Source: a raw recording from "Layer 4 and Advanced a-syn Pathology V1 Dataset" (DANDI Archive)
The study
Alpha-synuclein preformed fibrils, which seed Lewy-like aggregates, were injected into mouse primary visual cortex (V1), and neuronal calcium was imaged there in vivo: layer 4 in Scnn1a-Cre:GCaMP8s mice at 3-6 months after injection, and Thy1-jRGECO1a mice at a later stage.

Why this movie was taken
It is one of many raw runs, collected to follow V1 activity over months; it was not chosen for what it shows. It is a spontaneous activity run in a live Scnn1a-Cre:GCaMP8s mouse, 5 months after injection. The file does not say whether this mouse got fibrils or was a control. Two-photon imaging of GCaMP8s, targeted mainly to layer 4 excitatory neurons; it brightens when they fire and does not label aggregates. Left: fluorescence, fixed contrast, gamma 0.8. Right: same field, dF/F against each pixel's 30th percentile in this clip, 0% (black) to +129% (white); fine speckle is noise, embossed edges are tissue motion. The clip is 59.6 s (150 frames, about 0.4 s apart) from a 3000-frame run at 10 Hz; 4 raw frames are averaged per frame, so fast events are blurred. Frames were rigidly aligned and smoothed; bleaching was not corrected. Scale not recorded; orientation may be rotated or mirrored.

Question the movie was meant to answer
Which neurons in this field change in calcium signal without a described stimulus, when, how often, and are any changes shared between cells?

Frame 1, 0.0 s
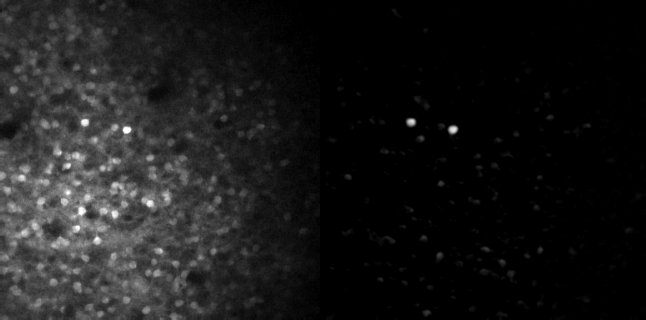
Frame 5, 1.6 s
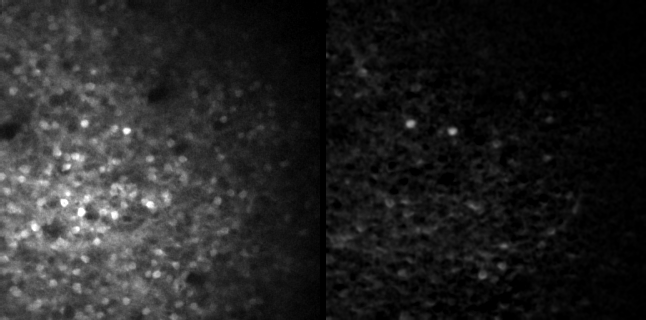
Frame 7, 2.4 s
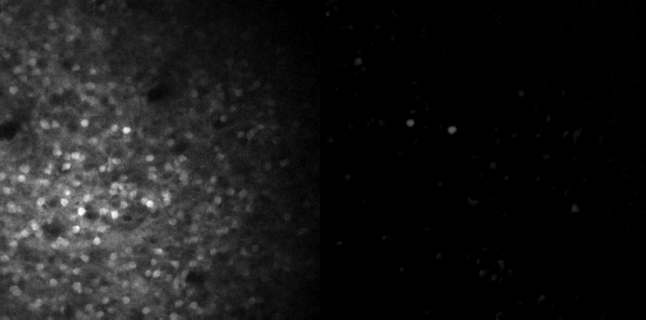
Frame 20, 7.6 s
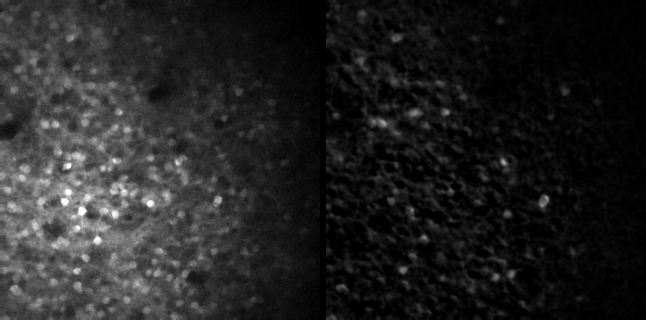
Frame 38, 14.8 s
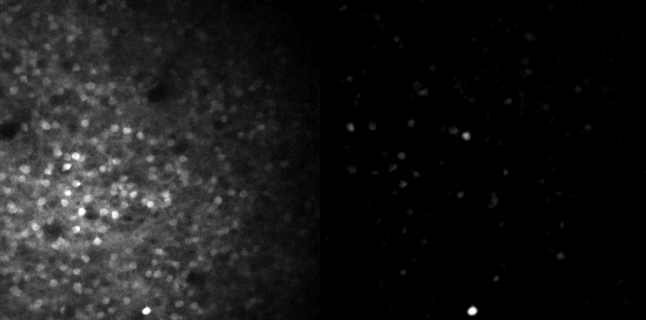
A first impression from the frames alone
Several neurons burst in the same order twice, about half a minute apart. Seen in frames and notes: a first pass runs starting pair (0 s), margin cell (about 7.6 s), edge soma (13.2 s), side soma with companion (about 18.4 s), clipped edge soma (about 24.4 s). A second pass runs starting pair (36.8 s), margin cell (about 42.4 s), edge soma (about 46.8 s), side soma (about 47.6 s), clipped soma (about 49.6 s). The order is the same and the second pass is shorter, with lags shrinking from about 37 s to 25 s. The notes treat these repeats cell by cell and do not comment on the order. Established knowledge: slow ordered sequences lasting tens of seconds to minutes have been reported in entorhinal cortex, and cortical state fluctuates very slowly. Inference: a slow state cycle could visit groups of layer 4 cells in a preferred order. Against it: the cells were chosen after looking, there are fewer than two cycles, and there are extra bursts (margin cell at 30 s, edge soma at 54.4 s, one pair member at 12.4 and 29-35 s). Slow drift through depth that returns could also bring cells back in order.

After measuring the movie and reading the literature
Two loose cell groups return; fine order does not
In one minute of mouse visual cortex, two loose groups of neurons lit up one after the other and did so again about half a minute later (55 of 66 cells fit), but no finer order was found inside the groups, and a slow shift of the imaging depth could explain part of it.

Two tests first. The coarse return of cell groups, which I had dismissed, exceeds chance. A direct depth measurement cannot be made from these files.

The first reader chose six neurons and saw one order twice. All six fit: the pair at 0 and 36.8 s, margin cell 6.8 and 40.8 s, edge soma 13.2 and 46.4 s, side soma 18.0 and about 46.5 s, clipped soma about 23 and 48.8 s. In the second pass the edge and side somata are nearly simultaneous, and three of six also burst outside the scheme.

Among 147 strongly active regions, 66 had events in both passes. Their onset ranks correlate at 0.43, and 55 of 66 keep their half: cells active before 12 s tend to return before 45 s, later cells later. This survives surrogates that move co-active clusters together (0 of 400) and surrogates free to choose their own windows (p 0.008 or lower). A coarse alternation of two groups is therefore present. With two groups seen twice, "order" means only alternation.

Finer order was not found. In the late group, rho is -0.22 in 42 cells, and definitions range from -0.29 to +0.18. The early group is positive (0.40, 23 cells) but not beyond surrogates (p 0.12). Order implanted in half of the cells was detected; in a quarter or fewer it would be missed. Repeated chains of five or more cells occur in 64% of surrogates of the 40 brightest cells, although the seven-step chain found there is borderline (p 0.04).

The cause is untested. Removing components of supposedly static pixels lowers the pattern to 47 of 71, below every time-shifted control. That points to depth change or to neuropil signal in those pixels. Against pure depth, the edge soma rises 1.1 dF/F in one frame, and 33 of 43 sharp-onset cells keep the pattern. No running, pupil or fibril-group record is available.

The two-group return appears in two of five other movies before correction, and in one after it, the same mouse a month later; another run of this mouse lacks it.

Processing matters. The clip is 600 of 3000 raw frames, so it holds fewer than two cycles and cuts the pair's first onset. Averaging four frames blurs order below 0.4 s. Rigid alignment does not correct depth. Averaging could not create the group return; excerpting could make a one-off return look like a cycle.

The nearest paper opened, PMC10781645, found slow oscillations without sequences in visual cortex, which agrees. What remains new is small: a coarse group return in a layer 4-targeted field.

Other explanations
1. Slow depth change or motion, returning, produces much of the coarse group return: about 25%. For: static-pixel regression weakens the return in both movies of mouse 1303 that show it, more than shifted regressors; activity and static-pixel similarity correlate at 0.53; five components explain a median 49% of cell variance vs 28% shifted. Against: edge soma rises 1.1 dF/F in one 0.4 s frame, isolated compact somata change, epoch images correlate 0.94-0.98; sharp-onset cells keep the pattern. The static pixels may carry neuropil calcium, so this marker cannot separate depth from shared activity.
2. Pure chance with no real group return: about 6%. For: two visits only; peak lagged similarity p 0.285; common circular shifts of pass 2 reach rho 0.43 in 7 of 59; half-clip split gives rho 0.08, n 72. Against: checks.
3. A true fine ordered sequence over much of the population: about 4%. For: 6 of 6 named cells, whole-clip rho 0.43 (0.38 without them), early-group rho 0.40. Against: late group shows no positive order at the main setting, though implants in half the cells were detected there.
4. Display or splice artefact: under 1%; no identical frames, bursts present in the left panel.

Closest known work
Nearest, opened at passages: PMC10781645, minute-scale sequences in medial entorhinal cortex. Same: slow ordered calcium activity over tens of seconds. Differs: nearly all cells, tens of minutes; in its visual cortex recordings (19 sessions, 3 mice) ultraslow oscillations were not organised into sequences, and it suggests they might reflect running speed. Our result agrees.
PMC8376248 (opened at passages): recurring spontaneous co-active ensembles in layer 2/3 visual cortex. Same: groups return without stimulus change. Differs: layer, 81 ms frames, not alternation over tens of seconds.
PMC12021030 (opened at passages): spiking cascades in mouse forebrain tied to pupil. Differs: cycles 5.6 +/- 1.6 s.
PMC8643497 (opened at passages): fibril-seeded mice, higher spontaneous activity and synchrony in layer 2/3 somatosensory cortex. Differs: area, layer, no sequences.
PMC6458908 (not opened, abstract): infraslow cortical spiking.
What is left as new: at most, a coarse two-group return in a Scnn1a-Cre layer 4-targeted field, seen twice in one clip.

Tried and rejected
- "The groups do not return beyond chance" (my first version, from peak lagged similarity p 0.285): withdrawn after checks.
- "Late-group order is reversed" (also my first version; -0.41 with tight windows, p 0.018): narrowed to "no positive order". Low-tail p is 0.025 and 0.005 with independent shifts but 0.065-0.087 and 0.028-0.062 with cluster shifts, and the first-onset, high-threshold setting gives +0.18.
- Independent per-cell shifts as the only null: rejected because they destroy co-activity.
- Window scan, 95 pairs: rho -0.65 to 0.70, mean 0.07; other movies reach 0.71 and 0.63.
- Matching cells a month later: no consistent block match.

